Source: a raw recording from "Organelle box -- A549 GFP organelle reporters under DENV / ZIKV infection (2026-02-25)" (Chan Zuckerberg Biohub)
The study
Live A549 human lung adenocarcinoma cells, each well carrying one GFP-tagged organelle marker, were filmed on a spinning-disk confocal in two uninfected wells, a dengue-virus well and a Zika-virus well.

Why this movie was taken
It is one of 9 fields from dengue well C1 with the EDC4 marker, part of a systematic collection and not chosen for what it shows. Fields of one well may overlap and are not independent replicates. Left panel: GFP-tagged EDC4, a marker for P-bodies, as a maximum projection that may not span the whole cell depth, shown with gamma 0.7 and fixed contrast; the brightest parts can saturate. Right panel: label-free phase of the same field, one plane, reconstructed from brightfield. Scale 0.352 µm per pixel. Only 4 frames, at 0, 6, 12 and 18 h after the first; filming began a few hours after virus was added, exact delay and dose not given. No channel reports which cells are infected. Cells can move, divide or detach unseen between frames. Bleaching, drift and focus are uncorrected.

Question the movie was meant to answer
In a well given dengue virus, do the EDC4-GFP signal and its distribution, or the cells' number and shape, change over 18 h, and does any change differ from uninfected wells?

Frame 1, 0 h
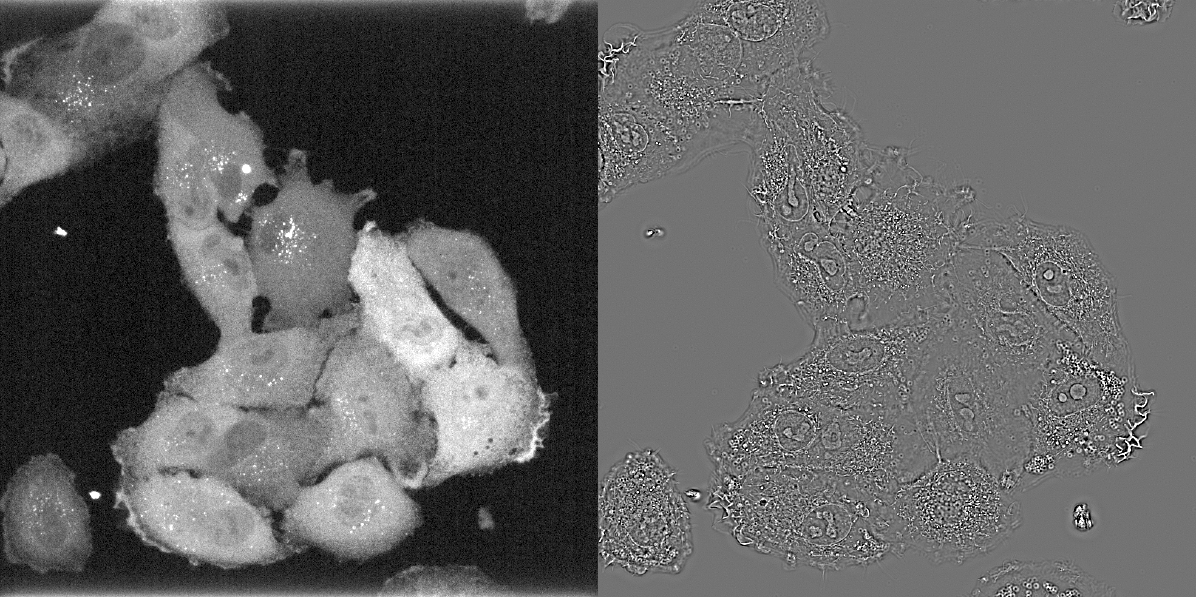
These A549 cells each divide EDC4 between a dispersed cytoplasmic pool and P-bodies, membraneless condensates of RNA and protein. EDC4 is a scaffold that brings the decapping enzyme DCP2 together with its activator DCP1; once decapped, an mRNA is open to degradation by the exonuclease XRN1. P-bodies also store untranslated mRNAs, so their number and size vary with mRNA supply and translation. Dengue's RNA genome replicates on remodelled ER membranes in the cytoplasm. In other studies, flaviviruses co-opt P-body proteins such as DDX6, can reduce P-body number, and stall XRN1 on viral RNA. The movie asks whether EDC4 is redistributed or cells are lost.

At this first time point, already hours after virus addition and so not a true uninfected baseline, most cells hold discrete EDC4 puncta over a strong diffuse signal that is weaker in nuclei. Several cells gather puncta beside the nucleus, most densely in the spiky-edged cell; some of these may be aggregates or vesicles rather than P-bodies. Two cells have a much brighter diffuse pool with few distinct puncta, probably reflecting higher tag expression, which can mask small granules. The cells are spread and mostly joined in an island, with intact nuclei and nucleoli and no obvious widespread cell damage. Which are infected is unknown.

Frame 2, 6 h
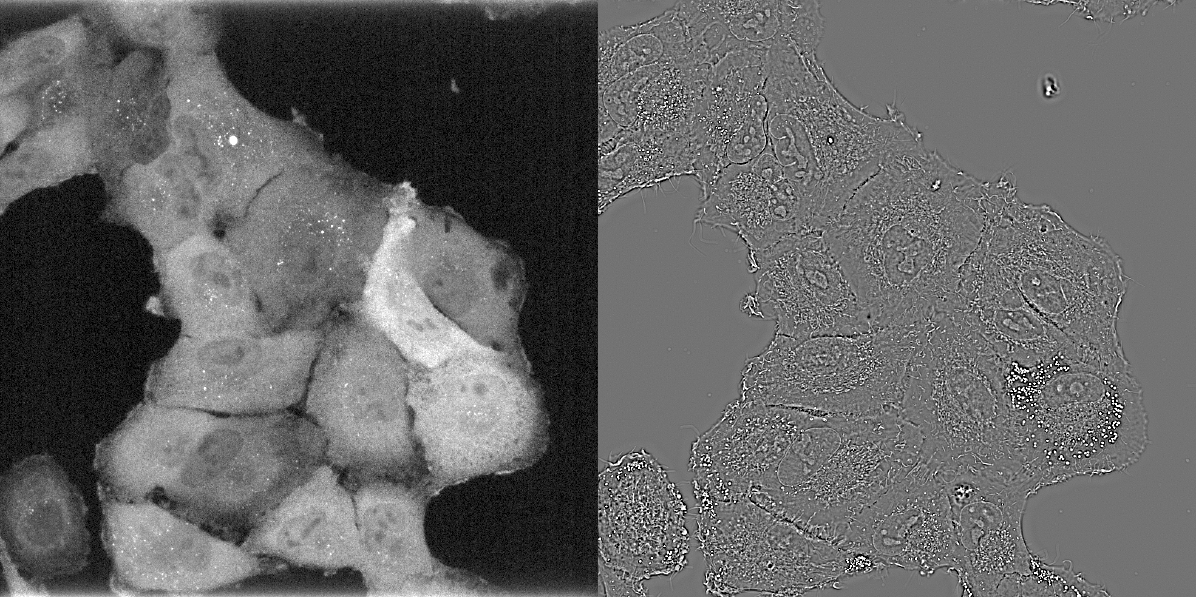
Many cells now hold fewer, smaller or fainter EDC4 puncta, while their diffuse pool persists, which suggests that some P-bodies have dissolved or shrunk. Distinct puncta fall from about 58 to 30 per 10,000 µm² of cell area; their number falls by a third, and spreading of the cells accounts for the rest. The formerly spiky-edged cell has flattened against its neighbours, and its dense cluster has loosened into puncta scattered around the nucleus. Loss is also clear in several cells of the lower island, but not in all. The diffuse signal drops only about a tenth while puncta lose contrast against it, so bleaching alone is an unlikely explanation, though thinner cells or a focus change could hide small granules. One large bright body in the upper island persists, but it saturates and cannot test for bleaching.

Dengue need not be the cause. Puncta also become sparser over these 6 h in four fields from the two uninfected wells, by about a tenth to a half, so recovery from handling stress, spreading or altered mRNA supply and translation could explain much of the fall.

The cells have meanwhile spread and closed most gaps within the island, with no sign of widespread death. Two smaller, puncta-poor cells now lie where one rounded-oval cell lay at the lower edge, perhaps daughters of an unseen division or a cell that migrated in.

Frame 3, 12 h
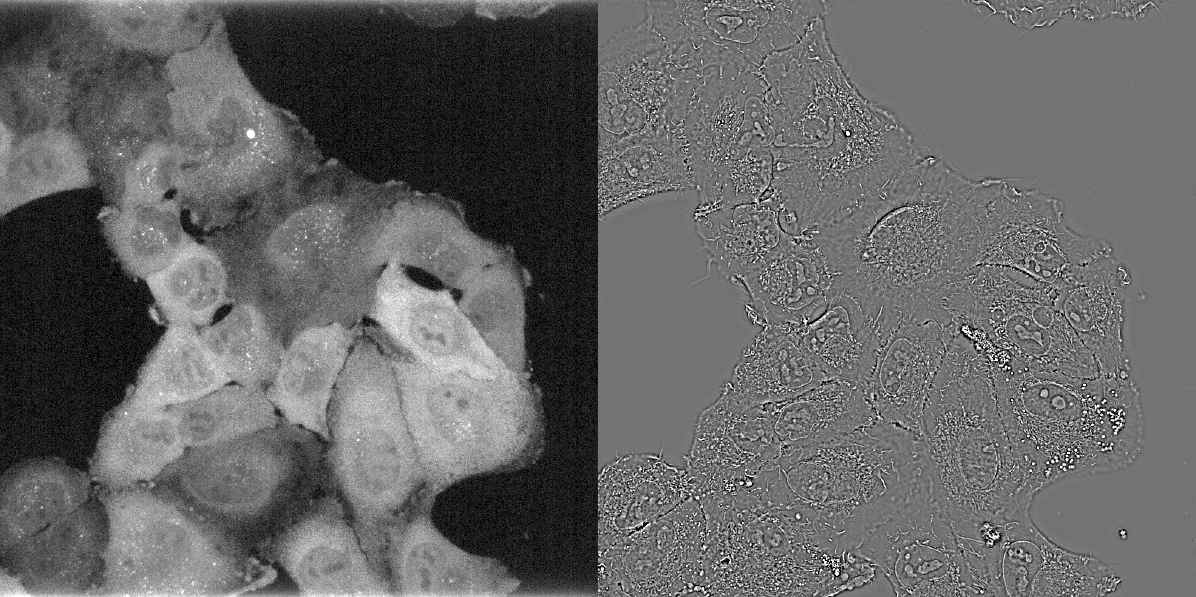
The island is still growing: it now holds more, smaller cells, about 25 nuclei in the field against about 21 at 6 h, so proliferation has probably continued despite virus exposure. The isolated cell beside the lower island has been replaced by two abutting cells with similarly weak EDC4-GFP, the best candidate for a division. Several compact cells along the left margin occupy ground previously covered by fewer, broader ones, although migration could contribute. Small gaps have opened between some neighbours, probably as cells shifted and pulled on their contacts; no widespread rounding or loss suggests cell death.

P-body loss has slowed and is not uniform: the density of distinct puncta across the field is only slightly below that at 6 h. The formerly spiky-edged cell, now large, thinly spread and dim, still has EDC4 puncta around its nucleus, though fainter than before. Several compact cells also have small puncta near their nuclei, while others have almost none. The large bright body persists too. Cell-cycle differences could add to this variation, because in human U2OS cells P-bodies disassemble around mitosis, re-form afterwards and are more numerous in S/G2 than in G1 [PMC3534667]. Without an infection marker, the mixed pattern cannot be assigned to dengue.

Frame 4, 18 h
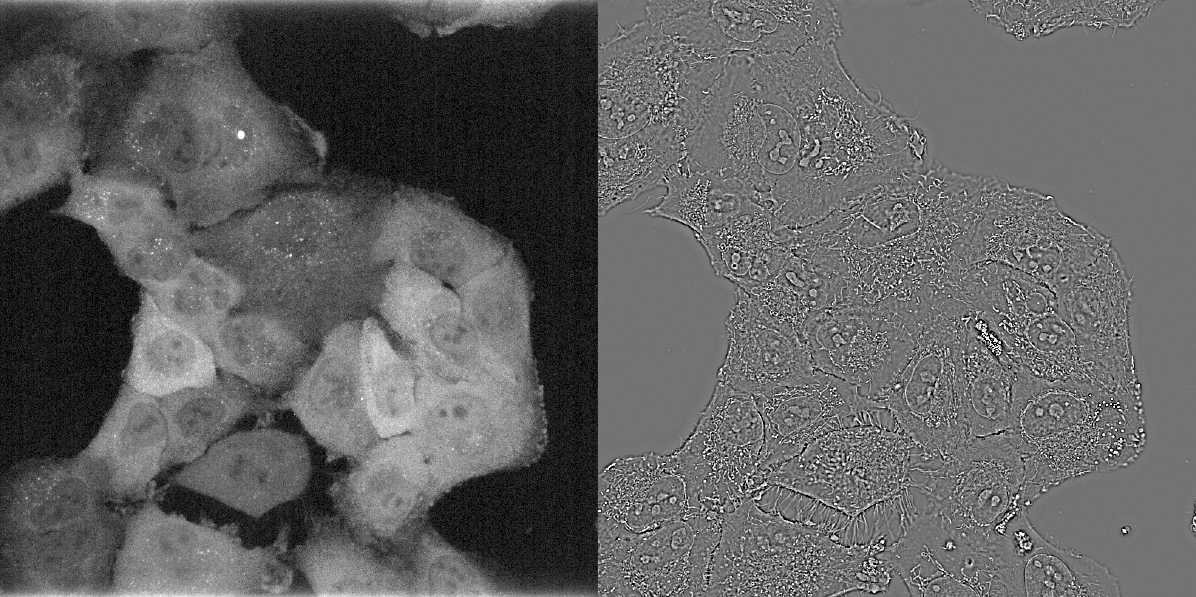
One cell in the lower island has pulled in its thin margins while its neighbours stay spread. It is now compact and smooth-edged, largely surrounded by bare gaps crossed by fine retraction fibres, which are membrane tethers left at old adhesion sites. Its few faint EDC4 puncta have become scarcely detectable, and its diffuse pool is nearly even across the cell, a contrast that was already weak at 12 h. The nuclear outline visible at 12 h can no longer be made out, although neighbours still show theirs, and the remaining dark patches could be condensing chromosomes or nucleoli. Together these signs fit entry into mitosis best: in U2OS cells most P-bodies disperse during or minutes before nuclear-envelope breakdown [PMC3534667]. Injury or a viral effect is not excluded, and its fate is unseen.

Elsewhere the layer remains intact, and the slit-like gaps seen at 12 h have largely closed, supporting cell movement rather than damage as their cause. A narrow, EDC4-bright cell now lies between the right-hand cells, through an unseen division or by moving in. The large dim cell and some compact left-margin cells keep perinuclear puncta, and the large bright body persists. After 18 h this field shows cell-to-cell variation, not uniform P-body loss or widespread death; none of it can be attributed to dengue here.

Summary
EDC4 moves between a dispersed cytoplasmic pool and P-bodies, condensates where mRNA decapping factors and untranslated mRNAs gather, so its puncta reflect mRNA supply and translation. At 0 h, already hours after virus addition, most A549 cells held puncta over a diffuse pool, and one spiky-edged cell packed them beside its nucleus. By 6 h many cells had fewer or fainter puncta while the diffuse pool persisted; density across the field roughly halved and then changed little. The spiky cell flattened, loosened its cluster and became the large dim cell that still had perinuclear puncta at 12 and 18 h, while many neighbours had few. The island gained smaller cells, from about 18 nuclei to about 26, probably through division plus migration, and slits seen at 12 h had largely closed by 18 h. At 18 h one lower-island cell had retracted, leaving fibres attached to the substrate, most likely on entering mitosis. Widespread rounding or loss did not occur.

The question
The movie answers it partly. EDC4 distribution changes: distinct puncta fall from about 58 per 10,000 µm² of cell area at 0 h to 30 at 6 h and 26–27 at 12 and 18 h. Four fields from the two uninfected wells start anywhere from 15 to 70 and also decline, by about a fifth to four fifths over 18 h, so puncta loss is not distinctive of the dengue well. Mean EDC4-GFP signal within cells falls by about 29% here, 21% in a second dengue field and 10–21% in the uninfected fields; uncorrected bleaching, focus and cell thickness limit this comparison. Cell number rises. Cell cover barely grows between 12 and 18 h in the two dengue fields but rises by 4–15% of the field in the uninfected ones, the clearest possible difference. Two fields of one dengue well cannot establish it, and neither starting density nor infection per cell is controlled. There is also no pre-virus baseline.

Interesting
1. One large EDC4-bright body appears in an upper-island cell in all four frames while small puncta fade. It coincides with a refractile object, so it could be a stable aggregate, engulfed debris or a less dynamic condensate; its persistence is fairly certain, its identity is not. A similar body persists in an uninfected cell, so it need not be viral. DCP1 and DDX6 staining, photobleaching recovery and cycloheximide treatment would help separate these.
2. The retracted cell at 18 h has almost no puncta, nearly even EDC4 and no visible nuclear outline. Uninfected cells with a metaphase plate are likewise compact, fringed by retraction fibres and evenly filled with EDC4, so early mitosis is the likeliest cause; its dark patches do not form a clear plate, and injury or nuclear-envelope leakage are alternatives. Filming every few minutes with DNA, death and viral-antigen labels would show its fate.
3. One right-hand cell carries many refractile granules, arranged around its nucleus at 6 h; at 12 and 18 h some lie toward its outer edge, and a separate clump lies at the border with neighbouring cells. They are perhaps lipid droplets or vacuoles. Dengue alters lipid droplets in other studies, but granules were present at 0 h, also occur in other cells of this field and crowd some uninfected cells, so a viral link is weak. BODIPY and LysoTracker with viral-antigen staining would test it.

